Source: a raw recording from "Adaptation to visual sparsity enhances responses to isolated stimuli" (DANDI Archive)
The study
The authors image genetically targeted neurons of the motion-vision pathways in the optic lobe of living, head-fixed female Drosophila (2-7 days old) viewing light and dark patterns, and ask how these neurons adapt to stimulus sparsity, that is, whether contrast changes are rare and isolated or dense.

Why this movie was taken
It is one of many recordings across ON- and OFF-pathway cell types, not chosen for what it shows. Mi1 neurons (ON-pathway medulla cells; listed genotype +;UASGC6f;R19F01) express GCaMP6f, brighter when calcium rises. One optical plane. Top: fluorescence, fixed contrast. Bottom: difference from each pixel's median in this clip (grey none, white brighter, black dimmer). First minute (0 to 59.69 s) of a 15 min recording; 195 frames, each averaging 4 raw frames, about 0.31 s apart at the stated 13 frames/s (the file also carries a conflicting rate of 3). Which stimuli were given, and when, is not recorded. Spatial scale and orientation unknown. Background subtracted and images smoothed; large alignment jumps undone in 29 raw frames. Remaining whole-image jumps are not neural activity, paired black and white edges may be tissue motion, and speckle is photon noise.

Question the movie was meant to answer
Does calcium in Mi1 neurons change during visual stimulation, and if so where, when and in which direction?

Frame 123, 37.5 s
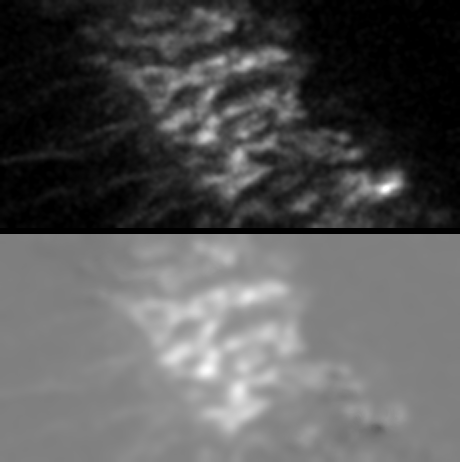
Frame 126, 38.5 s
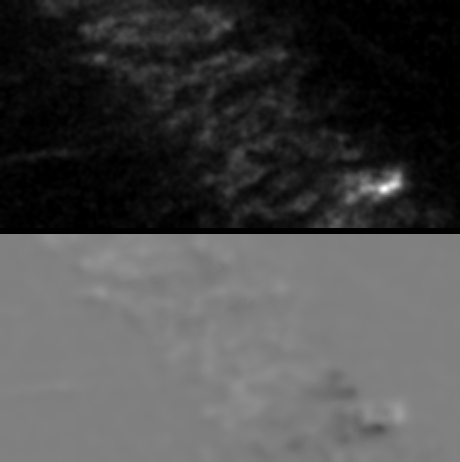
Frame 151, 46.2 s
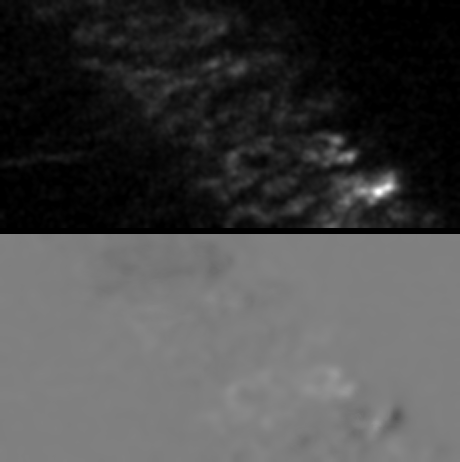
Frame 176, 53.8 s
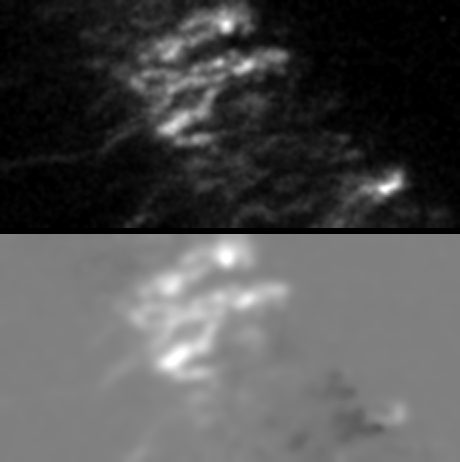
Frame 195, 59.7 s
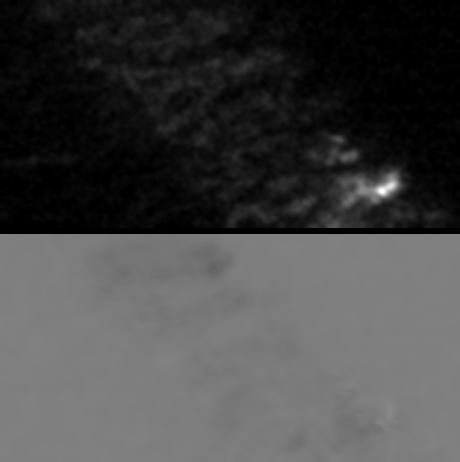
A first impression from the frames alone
A slow, stepwise relocation of activity across the map in about 5 s, unlike the subsecond passages. Strong confined activity occupies the marginal arbors and an edge ring at 51.1 s, mainly the curved arbors at 52.6 s, the far lattice at 53.8 to 54.5 s and little more than one far row at 56.0 s. Between 51.1 and 52.6 s the emphasis at the outer rim also moves from one patch to another nearer the far end. The notes treat these as separate local responses. Their common order suggests either a slow object or edge, or several patches lit in turn that happen to be ordered. Each location stays active for about a second or more, so these columns seem to be driven longer than during fast passages.

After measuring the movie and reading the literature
Eye-circuit activity jumps between two patches
In one fly's visual system, activity in one group of cells flared, partly flared again, and was then replaced by activity in a separate group, as two distinct episodes rather than one slowly travelling wave; what caused them could not be tested.

Brief whole-map responses dominate this clip. From about 20 s they mostly alternate in direction along the map, spanning about 0.3-0.7 s, with one ambiguous case near 50 s. A second Mi1 fly has responses at matching times for 10 of 10 sweeps examined, so these are probably stimulus-driven (inference).

Between the responses at 50 and 56.9 s, one sequence, seen once, is real and strong. It is not a gradual relocation. Near arbors light together at frame 166, fade, partly re-light at 171-172 and nearly vanish by 174. A non-overlapping far group lights together at 175-177 and narrows to one row. The supplied difference images, without my registration, show the same switch: pattern correlation is at least 0.48 within an episode and at most -0.03 between them. Peak order within the far episode runs backwards. Far arbors stay active for 1.9-3.7 s, but the first near pulse is as brief as a sweep, so only part of the 'driven longer' claim holds.

Tests that would settle the cause (stimulus log, eye tracking, other minutes of this recording) could not be run. One clue is that both changes, 2 of 2, coincide with image displacement. Of 6 non-sweep onsets, 3 have a step of at least 5 px within one frame, and 2 of 4 without this sequence. Permutation gives p 0.006-0.018, but circular shift gives 0.03-0.18. More seriously, 8 of 11 sweeps also have such steps, and a long displaced interval at frames 5-14 gave no such patch. Displacement may follow from activity or alignment instead of causing it.

The single time-matched fly lacks the near episode and shows a weak bump during the far one. Over 6 non-sweep events its counterparts are not above chance (p 0.35), though one peak, frame 140, lies beside the main event at 139. Another Mi1 movie has comparable local patches.

Processing: averaging four raw frames blurs order below 0.31 s and could make a fast spread look simultaneous, but cannot create two 3 s episodes. Median subtraction can create dark areas, and displacement can create paired edges, yet the top panel shows the same arbors brightening. One optical plane may hide activity between the patches. A plane or alignment contribution to the near half is not excluded.

Movement of the fly's view (35%) and static screen patches in turn (30%) are close rivals. Retinal movement is a known possibility (PMC10103069), not a finding here. The source abstract does not mention the sequence; its full text was not found.

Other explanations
1. Static screen patches shown in turn, about 30%. For: fixed, confined, partly sustained footprints; a weak 685 bump at 175-178; a 685 peak at frame 140 beside the main event at 139, so 1 of 6 non-sweep events has a clear counterpart. Against: no 685 response in the near interval; the counterpart test over 6 events gives p 0.35; residual changes are uncorrelated (-0.15 to 0.11, 98 frames). Different receptive-field coverage in 685 could hide local stimuli.

2. One slow object or edge, about 7%. For: near-then-far order. Against: gap at 174, joint far onset, reversed order in the far episode, p -50 peaking last at 181. With two main patches, the near-then-far order arises by chance half the time.

3. Spontaneous or state-linked local activity, about 12%. For: not seen in 685; 791 has patches. Nothing tests it.

4. Plane or alignment artefact producing the near episode, about 6%; as a contributor, about 15%. Against: near arbors brighten, fade and re-brighten under stable displacement; fixed structures still match the template (bright spot 0.955 against 0.956; far lattice 0.82 against 0.86, inside the 0.79-0.91 range). For: the far-lattice match is slightly lower, and part of the displacement may come from the authors' alignment. Shifts differ between windows, but the windows overlap and the left-fibre match is poor (0.4-0.7), so non-rigid tissue motion is suggested, not shown. The far episode lies at near-reference position.

Remaining about 10%: mixtures or causes not considered.

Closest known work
PMC10103069 (Fenk et al. 2022; opened, passages only), the nearest opened paper: Drosophila retinas move spontaneously to new stable positions, LC14 receptive fields shift with induced retinal movement, and movements under 1 degree activate HS and VS cells. Same: self-made image shifts drive visual neurons, if that is the cause here. Differs: measured retinal position and electrophysiology in LC14/HS/VS; here only Mi1 calcium and image displacement, no eye measurement. Left as new: only a description of one patch sequence in Mi1; the causal link would be new but is untested.
PMC8944591, PMC5584993 (not opened): light-driven photoreceptor microsaccades. PMC10168698 (not opened): walking-linked brain activity. PMC8371135, PMC5435463 (not opened): motion-pathway physiology and wiring.

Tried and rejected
Single travelling front: not supported. A sequence shared with the time-matched fly: not found. Recurrence of the near pattern outside its own neighbourhood: best correlation 0.56 for frame 166 and 0.35 for 172; the far pattern resembles sweep frames (0.75 with frame 27). Displacement as sufficient cause: frames 5-14 speak against it. Displacement as specific to local episodes: rejected, since 8 of 11 sweeps also have steps. Permutation p of 0.0 in a check used adjacent frames of the same events; superseded by a check. FFT shifts in 685 jump by about 25 px, probably stripe or repeat locking, and were not used, so the displacement test could not be repeated there. Raw unaveraged frames and the unaligned originals were not available.

